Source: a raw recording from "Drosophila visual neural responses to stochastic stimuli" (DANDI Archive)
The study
The authors image neurons of the motion-detection circuit in the optic lobe of living fruit flies during visual stimulation. They alter ion channel expression in single cell types to ask how the timing of a cell's signals affects the speed tuning of motion detection. Mi1 is one of the excitatory medulla inputs to the direction-selective T4 cells.

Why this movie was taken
It is one of many recordings, from a female control fly with no manipulation listed (Mi1_GC6f); others come from flies overexpressing the potassium channel slowpoke in Mi1. Mi1 neurons carry GCaMP6f (brighter when calcium rises), imaged by two-photon at 930 nm. One grey panel. The clip is an excerpt (raw frames 8533-9312 of 10105), 4 raw frames averaged per movie frame, about 0.31 s apart, 0 to 59.69 s, assuming 13 Hz (the series header says 3 Hz, taken as an error). Averaging can hide fast changes. Smoothed by 1 px; fixed contrast; no bleaching correction. Frames appear already motion-corrected, so jumps or black margins may remain. Stripes or uniform flicker are probably stray stimulus light. What was shown, and when, is not stored. Scale and orientation are not recorded; no structures are labelled.

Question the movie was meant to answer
How does calcium in control Mi1 neurons behave over time during a visual stimulus session, and where in the field does it change, if at all?

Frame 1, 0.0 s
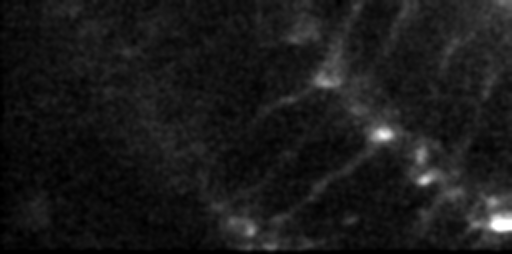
Mi1 is a columnar neuron of the fly medulla, with roughly one per visual column, so each cell samples one point in visual space. From other work, its cell body lies distally, its dendrites branch in M1 and M5, its output arbour lies in M9/10 [PMC6845231], and it excites T4 with acetylcholine [PMC7655108]. L1 releases glutamate, which inhibits Mi1. When light rises, L1 hyperpolarises, the inhibition lifts and Mi1 depolarises, making it an ON cell. That response needs the glutamate-gated chloride channel GluClα in the brain, yet survives when Mi1 alone lacks it, so other routes, partly GABAergic, also contribute [PMC6845231]. Mi1's signals are largely graded, and their time course helps set T4's speed tuning. Slowpoke, a calcium-activated potassium channel, is overexpressed in other flies to alter it; this is a control.

Here several Mi1 cells lie in one optical plane. Their swellings line up in a row, probably M5, with neurites on both sides. One long thin neurite runs from a swelling toward a second layer of faint patches. A dim rounded body, probably a soma, lies beyond that layer, so it is more likely M1 than M9/10, although orientation is not recorded. GCaMP6f is brightest in the swellings, as expected where arbour membrane is packed. One frame cannot separate high calcium from more indicator or better focus.

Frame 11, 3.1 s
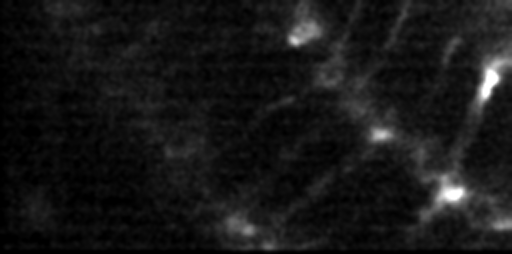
Mi1 cells are switching on and off one column at a time, as expected if each follows the light at its own point in visual space. By 3.1 s one cell has lit up along its length: a neurite segment on the far side of the row from the second layer, and the swelling it leads to, are both dim at 2.5 s and bright 0.6 s later. The swelling at the end of the row, bright at 0.0 and 2.2 s, has meanwhile dimmed.

The swelling with the long neurite is bright at 0.0, 1.2–1.5 and 3.1 s and weak in between. The neurite and a small second-layer site near its end rise with it, so these are probably two arbours of one cell sharing one depolarisation. The larger second-layer cluster beside that site follows less closely, peaking at 1.5 s, just after the swelling, and may belong to another column.

Neighbours changing in opposite directions argue against focus or stray light, so much of this brightness is calcium. Probably local brightening relieves inhibition and opens calcium channels, but the unstored stimulus leaves this untested. Falls within 0.6 s partly reflect GCaMP6f's own decay.

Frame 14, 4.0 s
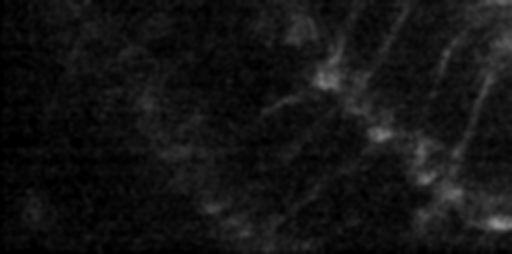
The strongly active Mi1 cell is returning toward rest while its neighbours follow their own schedules. Its swelling in the row has lost about half of its rise by 3.4 s, when the bright stretch of neurite keeps rather more, and both are low by 3.7 s. Calcium may clear more slowly in the neurite, but the display is clipped and the scan reads these two places about 30 ms apart, so part of the lag is not biological.

The linked swelling peaks at 3.4 s together with its long neurite and the small second-layer site, then all fade, which supports a signal shared along one cell. The larger second-layer cluster shows no new peak, as if it held other cells' arbours. A diffuse site further along the second layer flares at 3.4 s on its own.

By 4.0 s a swelling nearer the other end of the row and the lobed swelling brighten modestly, while the far-end swelling barely changes, so the decline is not general. Light probably fell in the fading cells' columns, restoring inhibition, or their ON response was simply transient. GCaMP6f decay limits how fast calcium can appear to fall.

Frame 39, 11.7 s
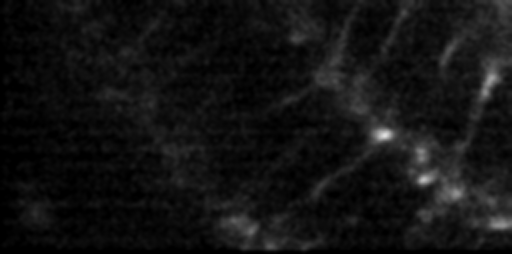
Individual Mi1 cells keep taking turns, each with brief calcium rises and no lasting shift across the layer. The cell that lit up at 3.1 s fires again at 5.5–5.8 s and 11.1–11.4 s, in both thick neurite and swelling. The linked swelling peaks at 4.9, 7.1 and 8.9 s and is rising again at 11.7 s, with its long neurite clearest at those times, as expected if depolarisation spreads along one cell. The far-end swelling fires most often, near 4.3, 5.5, 7.4, 9.8 and 10.8 s.

A curved neurite flares at 6.5 s while the upper lobe of the lobed swelling rises modestly, so the two may be one cell. At 10.5 s a straight neurite brightens along with the swelling below it, beside the linked one. By 11.7 s the most active sites are the two lower lobes.

The larger second-layer cluster is moderately bright at 6.5 s when the linked swelling is weak, and dim at 7.1 s when that swelling is near its peak. Much of it therefore probably belongs to neighbouring Mi1 cells.

Such local timing would fit light fluctuating separately in each column, but a moving pattern or spontaneous activity remains possible.

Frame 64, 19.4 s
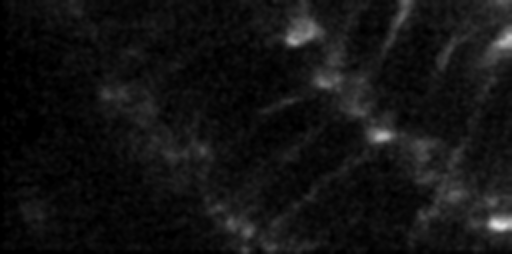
Mi1 cells keep responding column by column, and each returns to a low level between rises. At 12.6 s most of the row is dim while the curved neurite flares with the upper lobe, so the dip is not a whole-field loss of signal. Activity then moves among cells. The rounded swelling at the near end of the row rises at 12.3, 15.4, 17.5 and 19.4 s, falling back each time. The far-end swelling peaks at 13.2, 15.7 and 17.8 s, and the last rise is gone within about a second. The linked swelling peaks at 12.0, 13.5, 16.0, 17.5 and 19.1 s, while the cell with the thick neurite fires only once, at 16.0 s.

The two lower lobes are bright together at 11.7, 16.9 and 18.5 s and weak together at 12.9, 15.4 and 19.4 s. They are probably parts of one Mi1 arbour, or neighbours seeing similar light.

The larger second-layer cluster peaks at 13.8 s with the linked swelling weak but the swelling beside it clearly raised, so that neighbour is a better candidate for its parent. Repeated rises without progressive loss fit Mi1 responses to changing local light, but no repeating order reveals the stimulus.

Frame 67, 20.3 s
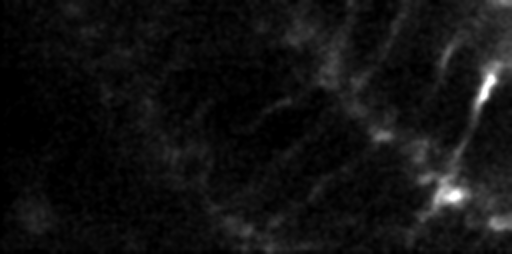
One Mi1 cell has switched on strongly along its length: its thick neurite and the swelling it enters in the row are only modestly brighter than background at 20.0 s, and both are near the display ceiling 0.3 s later. Most other cells in the row are low or falling, so this is a local calcium rise, probably depolarisation after inhibition lifted in that column. It is the same cell that fired at 3.1, 5.8, 11.1 and 16.0 s, so its response recurs about every 3–5 s. Neurite and swelling brighten within one averaged frame, so the direction of spread is unresolved. The thin stretch between them is dimmer, probably because it holds less indicator.

Just before, the curved neurite and the upper lobe both peak at 20.0 s and fade by 20.3 s, repeating their pairing and suggesting one cell, though no visible link joins them.

The near-end and far-end swellings have faded by 19.7 s. The larger second-layer cluster instead jumps at 19.7 s and is gone by 20.0 s, with the swelling beside the linked one partly raised. These staggered changes fit column-specific light, but could also include transient responses.

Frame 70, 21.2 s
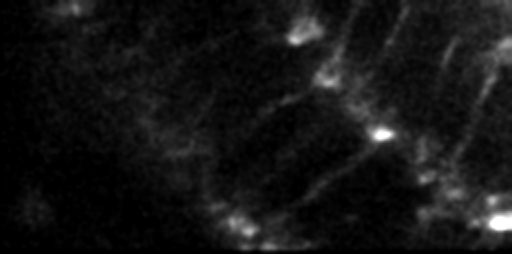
The Mi1 cell that switched on at 20.3 s is shutting off while cells in other columns switch on. Its swelling has lost about half of its rise by 20.6 s, when its neurite still holds about three quarters; both are low by 20.9 s and weak by 21.2 s. This repeats the lag seen near 3.4 s, so calcium may clear faster in the swelling, although the scan reads the two places at slightly different moments and the display was near its ceiling.

The far-end swelling is rising again by 20.9 s and saturates at 21.2 s. The linked swelling stays low until 20.9 s, then jumps at 21.2 s together with its long neurite and the small second-layer site, as expected for one cell. The larger second-layer cluster brightens too, but so does the swelling beside the linked one, so the cluster may again be that neighbour's arbour.

The near-end swellings also rise by 21.2 s, making this the broadest joint rise so far. Sharper focus could contribute, but the first cell's continued fall, with the upper lobe and curved neurite also low, favours calcium changes in several columns at once, probably as light brightens across them.

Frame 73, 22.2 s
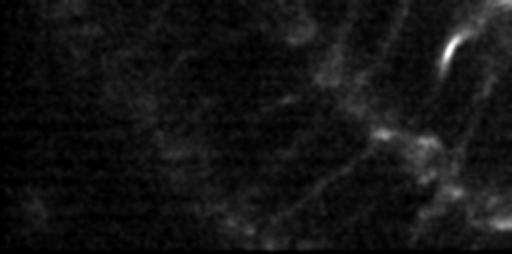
Most Mi1 cells in the plane fall back toward rest, then one switches on. The far-end swelling, the near-end swellings and the larger second-layer cluster have all dimmed by 21.5 s, while the linked swelling, its long neurite and the small second-layer site stay high and drop only by 21.8 s. A small focus change could add to the dimming around 21.8 s, but this staggering argues against a purely optical cause. Probably light fell across several columns, restoring inhibition, or their ON responses ended together.

The cluster fades a frame before the linked swelling, whereas the small site keeps pace with it, which again assigns the small site to the linked cell and the cluster to neighbours.

The curved neurite is faint at 21.8 s and near the ceiling at 22.2 s, as the upper lobe of the lobed swelling brightens more modestly. Their joint rise at 20.0 s now recurs, which strengthens the guess that they belong to one cell, though the connection remains unseen.

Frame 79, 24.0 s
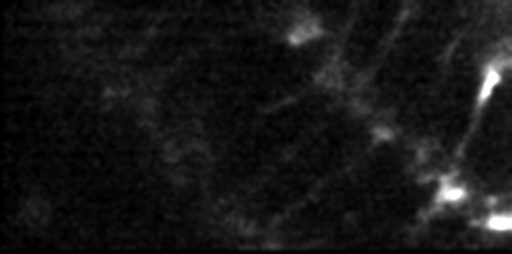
The Mi1 cell that fired at 20.3 s fires again, after other columns take brief turns. Its neurite and swelling begin to rise at 23.7 s and both reach the display ceiling at 24.0 s. The stretch between them now shows more clearly, strengthening the view that they are one cell. The far-end swelling jumps with it and the rounded near-end swelling rises, while the linked swelling stays low, so several but not all columns were probably driven together.

Earlier, the curved neurite fades over about 0.9 s. At 22.8 s the larger second-layer cluster is strong and the swelling beside the linked one partly raised, with the linked swelling itself moderate. At 23.1 s the straight neurite brightens with that same neighbouring swelling while the cluster is falling. That swelling therefore probably holds arbours of two cells, one feeding the cluster and one the straight neurite. It has dimmed by 23.4 s with the neurite still strong, another case of slower decline in a neurite.

Separate second-layer sites flare briefly at 22.5 and 23.7 s. These are probably arbours of other columns rather than one cluster.

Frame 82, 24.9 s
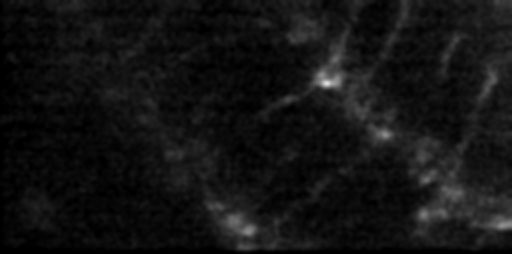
The Mi1 cell that fired at 24.0 s shuts down while others take over. Its swelling has lost more than half of its rise by 24.3 s, when the neurite still holds about 60%; both are weak by 24.9 s. This again fits slower clearance in the neurite, though saturation hides the true peaks and scan timing adds a little to the lag. The far-end and rounded near-end swellings decline too, probably because inhibition returned or transient ON responses ended.

Meanwhile the two lower lobes beside the fading cell peak together at 24.3 s with the upper lobe and curved neurite low, so the lobed swelling contains at least two cells. By 24.9 s the swelling next to the rounded one brightens with the neurites entering and leaving it, as expected for depolarisation along one cell.

In the second layer, a diffuse site is active at 24.3–24.6 s and fades as the cluster rises at 24.9 s. The part of the cluster's edge that brightens with the active swelling may be that cell's second arbour, but matched timing in one event does not prove a shared cell.

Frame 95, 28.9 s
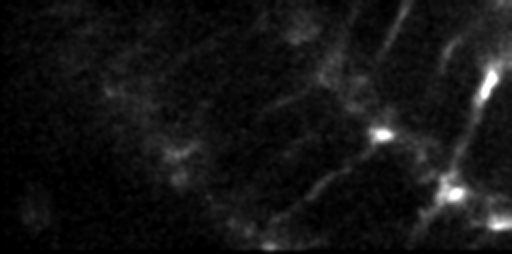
Mi1 cells in separate columns are rising together at times, and their paths are easier to trace. The linked swelling peaks at 25.5, 27.4 and 28.9 s, and the far-end swelling at 25.5 and 27.7 s and rises again at 28.9 s, though other swellings lie between them. The two columns are probably driven at similar times, but not in step: at 27.4 s only the linked cell is up.

At 25.5, 27.4 and 28.9 s the long neurite and the small second-layer site brighten with the linked swelling while the larger cluster is dim. That cluster is strong at 27.1 and 28.3 s, when the linked swelling is weak and the swelling beside it is clearly raised. The small site is therefore the linked cell's second arbour, and the cluster probably belongs to that neighbour.

The curved neurite and upper lobe peak together at 28.3 s, again supporting one cell. The two lower lobes reach only about half their earlier peaks, at 27.1 s. By 28.9 s the cell active at 20.3 and 24.0 s fires again, showing a process leaving its swelling toward the second layer, so its response persists.

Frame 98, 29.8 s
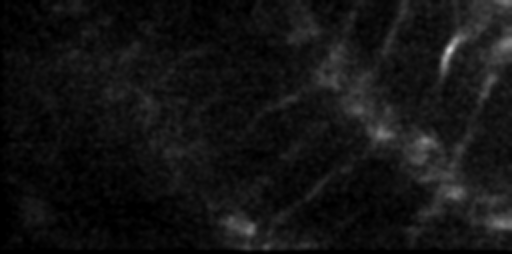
Mi1 cells that rose near 28.9 s are now shutting down, each at its own pace. The repeatedly active cell's swelling loses about 60% of its rise by 29.2 s while its neurite keeps more than half, and both are low by 29.5 s. The order again fits slower calcium decline in the neurite, although saturation hides the peaks and scan timing contributes. The far-end swelling is still climbing, peaks at 29.2 s and collapses by 29.5 s. The linked swelling declines over the same two frames. These cells probably lost their drive at different times as inhibition returned, or differ in how long their ON responses last.

The small second-layer site fades with the linked swelling, whereas the larger cluster brightens modestly by 29.8 s, together with a small rise in the swelling beside the linked one. This supports assigning the cluster to that neighbour.

By 29.8 s the curved neurite switches on sharply and the upper lobe rises with it, repeating their pairing against the general decline. A column-specific calcium rise therefore explains it better than focus.

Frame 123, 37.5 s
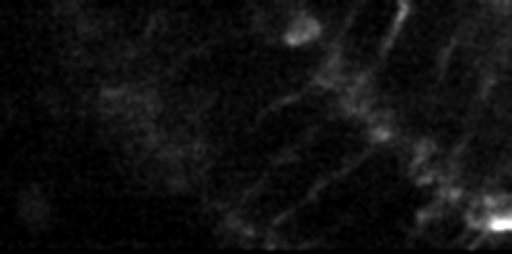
Mi1 cells peak in turn rather than together, so the columns are largely acting independently. The linked swelling peaks at 31.1, 33.2, 35.4 and 36.9 s, each time with its long neurite and the small second-layer site, as expected for one cell spanning two layers. The far-end swelling peaks at 30.8, 32.3, 34.5 and 37.2 s, and the repeatedly active cell only at 33.8 s. This order jumps along the row and does not repeat, which argues against one slow sweep.

The linked cell fires about every 2 s and the repeatedly active cell about every 4–5 s. Such even spacing, different in nearby cells, suggests that each cell's own recovery or an intrinsic rhythm may help set the timing, alongside changing local light.

The linked swelling is near rest when the far-end one peaks at 32.3 s and during 37.5 s, so their earlier pairing was not a fixed coupling. The rounded swelling and its neighbour rise together at 35.1 s and both fall back by 36.0 s; only the neighbour returns at 36.3 s, and only the rounded one at 37.2–37.5 s. They are therefore probably different cells. The larger cluster also brightens at 36.3 s with the linked swelling low.

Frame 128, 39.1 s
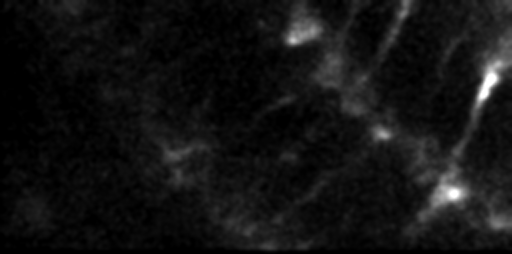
The repeatedly active Mi1 cell fires again after several other columns take short turns. Its neurite and swelling are still low at 38.5 s, begin rising together at 38.8 s and reach the display ceiling at 39.1 s, when a process leaving the swelling toward the second layer also shows. Both compartments reach about the same fraction of their peak at 38.8 s, so calcium enters them together at this time resolution, and the earlier lag on shutdown points more to slower clearance in the neurite than to delayed spread. The drive is probably renewed relief from inhibition.

The far-end swelling, saturated at 37.5 s, has collapsed by 37.8 s and stays low, so these adjacent cells are not locked together. The rounded swelling falls with it but recovers by 39.1 s. Its neighbour peaks at 38.5–38.8 s instead, confirming they act separately.

The larger second-layer cluster flares at 38.2 s together with the swelling beside the linked one, while the linked swelling stays low. This again points to that neighbour as the cluster's parent cell.

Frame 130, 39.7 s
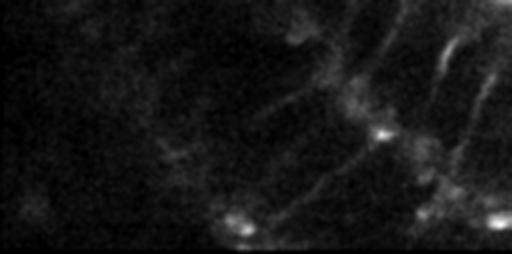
The repeatedly active Mi1 cell shuts down as drive passes to other columns. Its swelling has lost about 70% of its rise by 39.4 s while its neurite keeps half, and both are low by 39.7 s. After a joint rise at 38.8–39.1 s, this lag again suggests slower calcium clearance in the neurite, though saturation hides the peaks and scan timing adds a little.

As that cell falls, the linked and far-end swellings reach the ceiling at 39.4 s, and the curved neurite switches on with the upper lobe. Inhibition probably lifted in these columns as it returned in the first. The rounded swelling fades too, so the change is not general.

The long neurite and small second-layer site brighten with the linked swelling, consistent with one cell. The larger cluster stays dim at 39.4 s and flares only at 39.7 s, when the linked swelling is already declining. The swelling beside the linked one jumps in that same frame, so the cluster is better explained as that neighbour's arbour than as slow spread along the linked cell.

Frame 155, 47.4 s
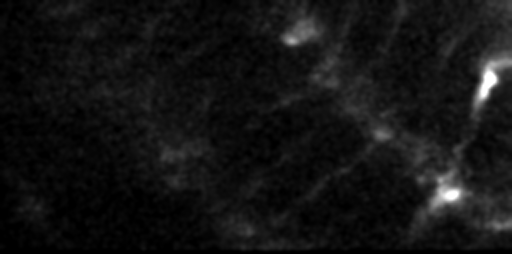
Mi1 cells continue to take separate turns, and a possible partnership between layers appears in another column. The rounded swelling is strong at 40.9, 43.7 and 45.5 s and weak between, and a diffuse second-layer site rises and falls with it. They could be two arbours of one cell, but no link is visible, and the site peaks again at 47.1 s, a frame before the rounded swelling does, so a shared light pattern could also match them.

The linked swelling is near the ceiling with its long neurite and small second-layer site at 40.6–40.9, 42.2, 44.9 and 46.5 s, close to its usual 2 s spacing. The curved neurite saturates at 46.2 s with the upper lobe, as the far-end swelling peaks.

The repeatedly active cell fires at 41.5 s, only 2.5 s after its last rise, and then not until 47.4 s, when it is near the ceiling in neurite and swelling with a process running toward the second layer. Its undiminished response argues against lasting adaptation or bleaching in this cell. Probably inhibition was lifted again in its column, or the cell had recovered from its last rise.

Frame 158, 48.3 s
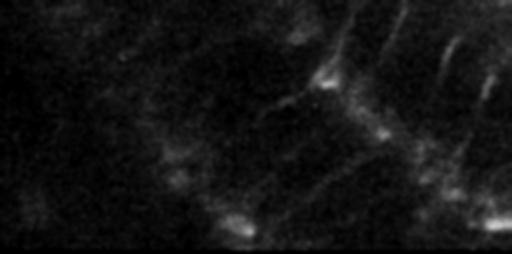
The repeatedly active Mi1 cell shuts down while its neighbours take over. Its swelling has lost about half of its rise by 47.7 s, when its neurite keeps about two thirds, and both are low from 48.0 s. The lag again fits slower calcium clearance in the neurite, although saturation hides the starting peaks and scan timing contributes. Inhibition probably returned in this column, or the ON response ended.

The curved neurite switches on at 47.7 s with a modest rise in the upper lobe, repeating their pairing, and is fading by 48.3 s. The swelling next to the rounded one, still at rest at 48.0 s, brightens at 48.3 s along with its entering and leaving neurites, as expected for depolarisation along one cell.

The rounded swelling is down by half at 47.7 s and low by 48.0 s, whereas the diffuse second-layer site had mostly faded before that and recovers at 48.3 s while the rounded swelling stays weak. My pairing of the two was therefore too simple, and the site probably belongs at least partly to another cell.

The far-end swelling and larger second-layer cluster rise at 48.3 s, with the linked swelling low and the swelling beside it raised.

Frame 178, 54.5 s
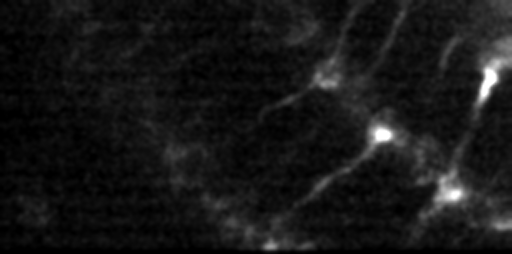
The repeatedly active Mi1 cell fires twice within about 3 s, resting in between, so its column probably regains and loses drive quickly. Its neurite and swelling saturate at 51.4 s, are low at 52.3 and 53.5 s, and saturate again at 54.5 s, with a process running toward the second layer. A diffuse patch beyond the thick neurite's far end brightens at both peaks. If the second layer is M1, this patch could be near the cell's output arbour in M9/10.

The cell's partners differ. At 51.4 s the linked swelling stays low, but at 54.5 s it saturates with its long neurite and the small second-layer site, again fitting one cell across two layers. The larger cluster is low then and the far-end swelling is at rest. The linked swelling also peaks at 48.9, 50.8 and 52.6 s, so its faster rhythm continues.

Between the active cell's peaks, the curved neurite flares at 52.0–52.3 s and the rounded swelling at 53.5 s, with the diffuse second-layer site low, further weakening that pairing. At 53.8 s the cluster, the swelling beside the linked one and the straight neurite flare together.

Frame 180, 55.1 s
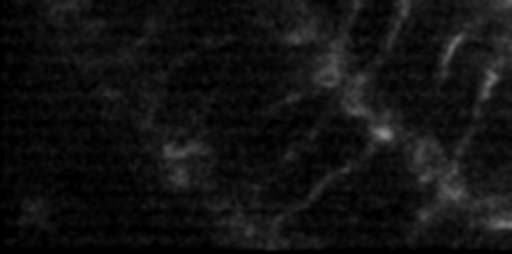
The Mi1 cells that peaked together at 54.5 s shut down at about the same time, while a neighbour fires briefly. The repeatedly active cell's swelling has lost about two thirds of its rise by 54.8 s with its thick neurite holding just over half, and both are low by 55.1 s. In the linked cell the long neurite and small second-layer site have fallen to about half at 54.8 s, while the swelling appears to keep about 70%, and all are low by 55.1 s. That apparent reversal is weak evidence, because clipping hides the swelling's early decline and the scan reads the small site later than the swelling. One event cannot decide whether slower clearance is confined to the thick neurite.

The curved neurite flares at 54.8 s together with the upper lobe, then fades by 55.1 s, repeating their pairing. By then the diffuse second-layer site rises clearly and the swelling beside the linked one slightly, so the decline is not purely focus. Inhibition probably returned in some columns as it lifted in others.

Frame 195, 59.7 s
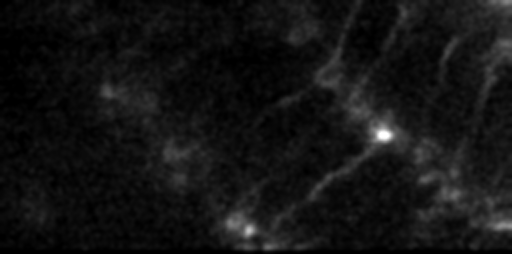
Mi1 cells are still taking separate turns at the end of the minute, so calcium in this control fly stays column-specific and recurrent. The rounded swelling peaks at 56.0 and 58.5 s. A straight neurite and the swelling below it peak together at 56.3 s, and the neurite is still strong at 56.6 s when the swelling has fallen, another slower decline in a neurite. The curved neurite and upper lobe flare at 56.9 s, and the far-end and linked swellings peak together at 57.5 s. The repeatedly active cell saturates in neurite and swelling at 58.2 s and is low by 59.1 s, when the swelling beside the rounded one brightens. Probably each cell follows its own local light, limited by its own recovery time, though the stimulus remains unknown.

Most cells still reach their early peaks, so there is no general run-down, although clipping hides modest losses. The two lower lobes are the exception: they have stayed low since 24.3 s apart from a half-size rise at 27.1 s.

At 59.7 s the linked swelling is strong with its long neurite, and the larger cluster is bright too, but a faint parallel process reaches the cluster, which favours a neighbouring column seeing similar light.

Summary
Mi1 neurons carry ON signals down single medulla columns. From other work, brightening relieves L1's glutamate inhibition, with other, partly GABAergic, routes helping [PMC6845231], so Mi1 depolarises, calcium enters and acetylcholine reaches T4. Here GCaMP6f reports calcium in several Mi1 cells whose swellings form a row (probably M5). A second layer of arbours lies on the side of a soma-like body, so it is more likely M1 than M9/10.

The cells took turns, each rising for about half a second. One cell fired along neurite and swelling 14 times (3.1, 5.8, 11.1, 16.0, 20.3, 24.0, 28.9, 33.8, 39.1, 41.5, 47.4, 51.4, 54.5 and 58.2 s). The swelling with the long neurite fired about every 2 s, with its neurite and a small second-layer site. Neighbours sometimes rose together (21.2 s) but were uncorrelated overall. Changing local light may drive this, but the stimulus is unknown and the cells' own rhythm may contribute. Most cells reached similar peaks to the end.

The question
The movie answers this partly. Control Mi1 calcium rises and falls repeatedly, column by column, in the row of swellings, their neurites and the second-layer arbours. There is no general drift, but two lower lobes of one swelling, active until 24.3 s, then stayed low apart from a half-size rise at 27.1 s, although their resting signal was unchanged. The 20.3 s frame shows one cell strongly active while the linked swelling is weak; at 31.1 s the reverse holds, and at 28.9 and 54.5 s both are strong. Opposite changes in neighbours argue against focus or stray light as the main cause. Two other control recordings changed over several seconds, one nearly in unison, so this brief, separate pattern is not universal in controls and probably depends on the stimulus or state. Without stimulus timing, ON selectivity, latency and tuning cannot be read. Averaging hides fast kinetics, clipping hides peak size, and one control cannot show slowpoke's effect.

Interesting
1. Single cells fire at unusually even intervals: about 4.2 s in the repeatedly active cell and 2.0 s in the linked one, with a spread near 25% of the mean where random timing would give 60–70%. A recovery period after each rise, or an intrinsic rhythm, may shape the response to light (moderate confidence); a structured stimulus could also do this. Recordings in darkness and with known noise would test it.

2. Timing assigns arbours to cells. The small second-layer site follows the linked swelling almost exactly, the curved neurite follows the upper lobe, and a site at the cluster's edge follows the swelling next to the rounded one. The larger cluster instead follows part of the swelling beside the linked one, which seems to hold two cells (moderate to high confidence). Single-cell labelling with volumetric imaging would confirm this.

3. Neurites often dim after their swelling: 0.31 s after its peak the repeatedly active cell's swelling keeps about 35% of its rise and its thick neurite 50–57%, and the linked cell's long neurite also usually falls more slowly. Line-by-line scanning offsets the two places by roughly 30 ms and explains part of the first lag, but in the linked cell it works the other way. Slower calcium clearance or stronger buffering in neurites is plausible (low to moderate confidence). Faster, unclipped imaging corrected for scan time would test it.

